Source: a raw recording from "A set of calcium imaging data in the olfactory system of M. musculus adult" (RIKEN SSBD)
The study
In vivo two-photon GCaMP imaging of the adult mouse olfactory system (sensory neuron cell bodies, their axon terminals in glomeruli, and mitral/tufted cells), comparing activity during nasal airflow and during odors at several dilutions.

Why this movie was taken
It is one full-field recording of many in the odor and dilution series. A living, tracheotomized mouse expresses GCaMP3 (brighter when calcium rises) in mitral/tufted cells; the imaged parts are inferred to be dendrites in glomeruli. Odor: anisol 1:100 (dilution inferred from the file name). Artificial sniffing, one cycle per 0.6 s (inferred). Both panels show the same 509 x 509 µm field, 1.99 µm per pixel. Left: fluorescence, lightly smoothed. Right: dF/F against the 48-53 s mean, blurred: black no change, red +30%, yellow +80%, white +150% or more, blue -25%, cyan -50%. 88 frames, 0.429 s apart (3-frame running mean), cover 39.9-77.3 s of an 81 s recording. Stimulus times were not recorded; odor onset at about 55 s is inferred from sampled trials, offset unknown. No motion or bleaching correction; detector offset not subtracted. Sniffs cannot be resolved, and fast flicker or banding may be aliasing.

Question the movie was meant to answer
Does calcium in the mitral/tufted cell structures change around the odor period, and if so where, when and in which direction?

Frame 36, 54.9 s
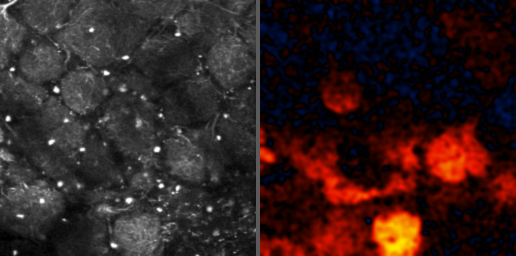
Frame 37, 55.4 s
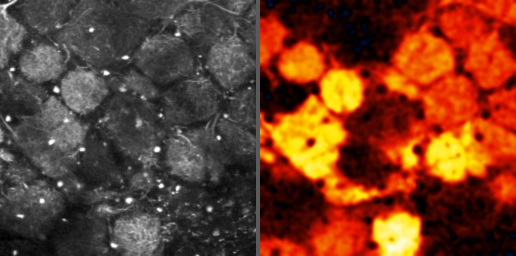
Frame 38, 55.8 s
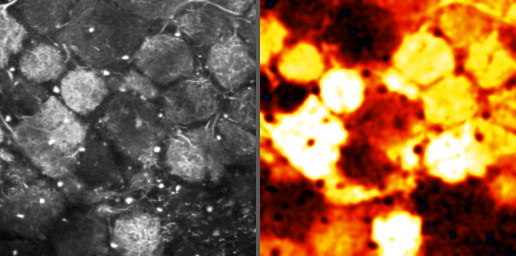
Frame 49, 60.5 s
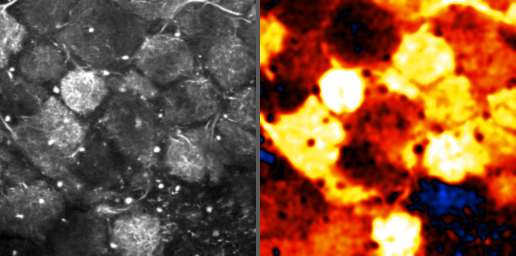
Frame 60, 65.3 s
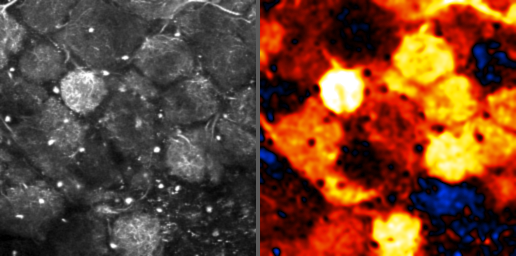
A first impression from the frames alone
One glomerulus responds to odor onset, fades during the odor, and surges again at the inferred offset. Seen: it rises with the population at 55.4-56.2 s and fades within a few seconds while its round neighbour stays at the display limit. It then brightens again at 67.4-68.3 s as that neighbour collapses, and declines by 70-73 s. The notes report weaker versions in two repeat trials. A second peak locked to the falling phase means its output signals both edges of the stimulus. Inference: its sensitive sensory axons may leave depolarization block as concentration falls, or it may be released from inhibition driven by the stronger glomeruli. The opposite signs in adjacent structures rule out focus change as the main cause.

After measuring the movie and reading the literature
One glomerulus flares when odor starts and stops
In one imaged field of a mouse olfactory bulb, one glomerulus lights up briefly as an odor arrives, stays weakly active for about ten seconds, then lights up again as its strongest neighbours switch off, in 3 of 3 trials; the cause is untested.

Each glomerulus gathers sensory axons of one receptor type and the tufts of the mitral and tufted cells that carry its output. What made it flare twice is untested: there is no odor trace, blank trial, dilution series or input imaging in what could be opened. What is seen is firm.

During 1:100 anisol most glomeruli in this field rise together near 55 s and many fall near 67.5-68 s. One small round glomerulus rises with them to dF/F 1.82, loses half of that rise within a second, sits at 0.28 for about ten seconds, then climbs to 1.25 as its strongest round neighbour falls. It does so in 3 of 3 trials. The same rise statistic never exceeds 0.11 before odor, against 0.76-1.06 at offset. Rise and neighbour's fall are inseparable at this frame rate. Pixels and quadrants all take part. Field shift is at most 0.4 pixel, no frame repeats, clipping is negligible, and the rise vanishes in the gap to the glomerulus above. Adjacent glomeruli change in opposite directions, which a focus shift cannot do, and a 3-frame mean cannot make two peaks 12 s apart.

Two amendments to the first reading. The onset peak varies (1.82, 1.26, 0.75) while the offset peak is steadier (1.25, 1.02, 0.96). And this glomerulus is one of 4 of 20 regions rising at offset, about a tenth of tiles in a hand-free count; one of the four barely responds to onset.

My inference is that it answers best to intermediate odor and is suppressed at full level, so it flares as concentration passes its window. Non-monotonic mitral/tufted glomeruli are common in awake mice. Inhibition and depolarization block look alike here, so the first reader's mechanisms are neither supported nor excluded. Evidence against my reading: the target is not consistently earliest at onset; another two-peaked glomerulus is the latest in 3 of 3; the plateau stays above baseline; the onset peak shrinks across trials without the offset peak following; glutamate imaging finds little evidence for such inhibition. True OFF excitation, or an airflow effect of the valve, remains possible.

OFF glomeruli are known, 2% of 91 regions in the nearest paper opened; external tufted cells showed none in almost 1000 pairs, and decrement signals in spiking mostly go the other way. Left as new is the paired-edge trace in one mitral/tufted glomerulus of one field, one odor. The source paper was not found, and its Figure S4 may already show it.

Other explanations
1. Circuit or intrinsic OFF excitation (rebound, decrement coding), about 20%. For: a glomerulus just above is nearly pure OFF; OFF glomeruli exist (PMC3578271). Against: target plateau above baseline; the response lasts seconds.
2. Airflow or pressure change at valve switching acting on mechanosensitive sensory neurons, about 13%. For: no blank trial or flow trace. Against: only 4 of 20 ROIs rise; lasts seconds. Not excluded.
3. Second pulse of the same odor, about 5%. Against: strongly driven glomeruli fall at that moment. A switch of odor or concentration is not excluded.
4. Change of artificial sniffing, about 6%. Untested, no trace.
5. Focus, drift, spread light, clipping, splicing, about 1%. Against: opposite signs in adjacent glomeruli, dark gap, shift at most 0.4 px, no duplicate frames.
Processing: a 3-frame mean blunts and widens peaks and blurs timing by about a frame; it cannot create two peaks 12 s apart. The baseline choice and clipped display black can rescale dF/F but not reorder times within one glomerulus. The excerpt (39.9-77.3 s of 81 s) ends before full recovery. Sniff aliasing could shape fine wiggles (a small bump near 71.5 s was not interpreted).

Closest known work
Nearest: PMC3578271 (opened by keyword): mouse juxtaglomerular layer; of 91 responding glomerular regions 87% ON, 11% inhibited, 2% OFF; OFF cells verified with several stimulus durations. Same: OFF at glomerular scale. Differs: not mitral/tufted-specific; no combined ON and OFF glomerulus in the passages read. Left as new: the paired ON and OFF trace with low plateau in a mitral/tufted glomerulus, repeated in 3 of 3 trials.
PMC11908152 (opened by keyword): nearly half of mitral/tufted glomeruli increase then decrease with concentration; no offset peak in the passages read.
PMC4219419 (opened by keyword): mitral cells occasionally OFF; none in almost 1000 external tufted cell-odor pairs; somata, not tufts.
PMC6397952 (opened): concentration-change coding; 41 of 49 selective for one direction, 46 of 49 fire less on decrements, mostly the opposite sign to this.
PMC8059884 (opened by keyword): glutamate input explains much temporal diversity; includes onset transients and slow returns after offset.
PMC3610170 (opened by keyword): sniff bursts at odor offset cause apparent responses in awake mice.
PMC8127944 (opened by keyword): cites inhibition-induced rebound in tufted cells.

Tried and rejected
Focus, drift, clipping, frame duplication and spread light were tested and rejected. Onset order was first read as the target lagging the bottom glomerulus; scan-time correction removed most of that lag, and no clear lead or lag remains. The correction assumes top-to-bottom scanning. One ROI time in a check (upper-left edge, Anisol_3, 53.18 s) is a noise crossing and was ignored; two offset times (TR2 66.77 s, Anisol_3; centre 71.53 s, Anisol_1) come from small changes and were not used. Opening a fourth trial failed. Ten searches were used; the one for depolarization block in vivo returned nothing direct; a review had no relevant passage.

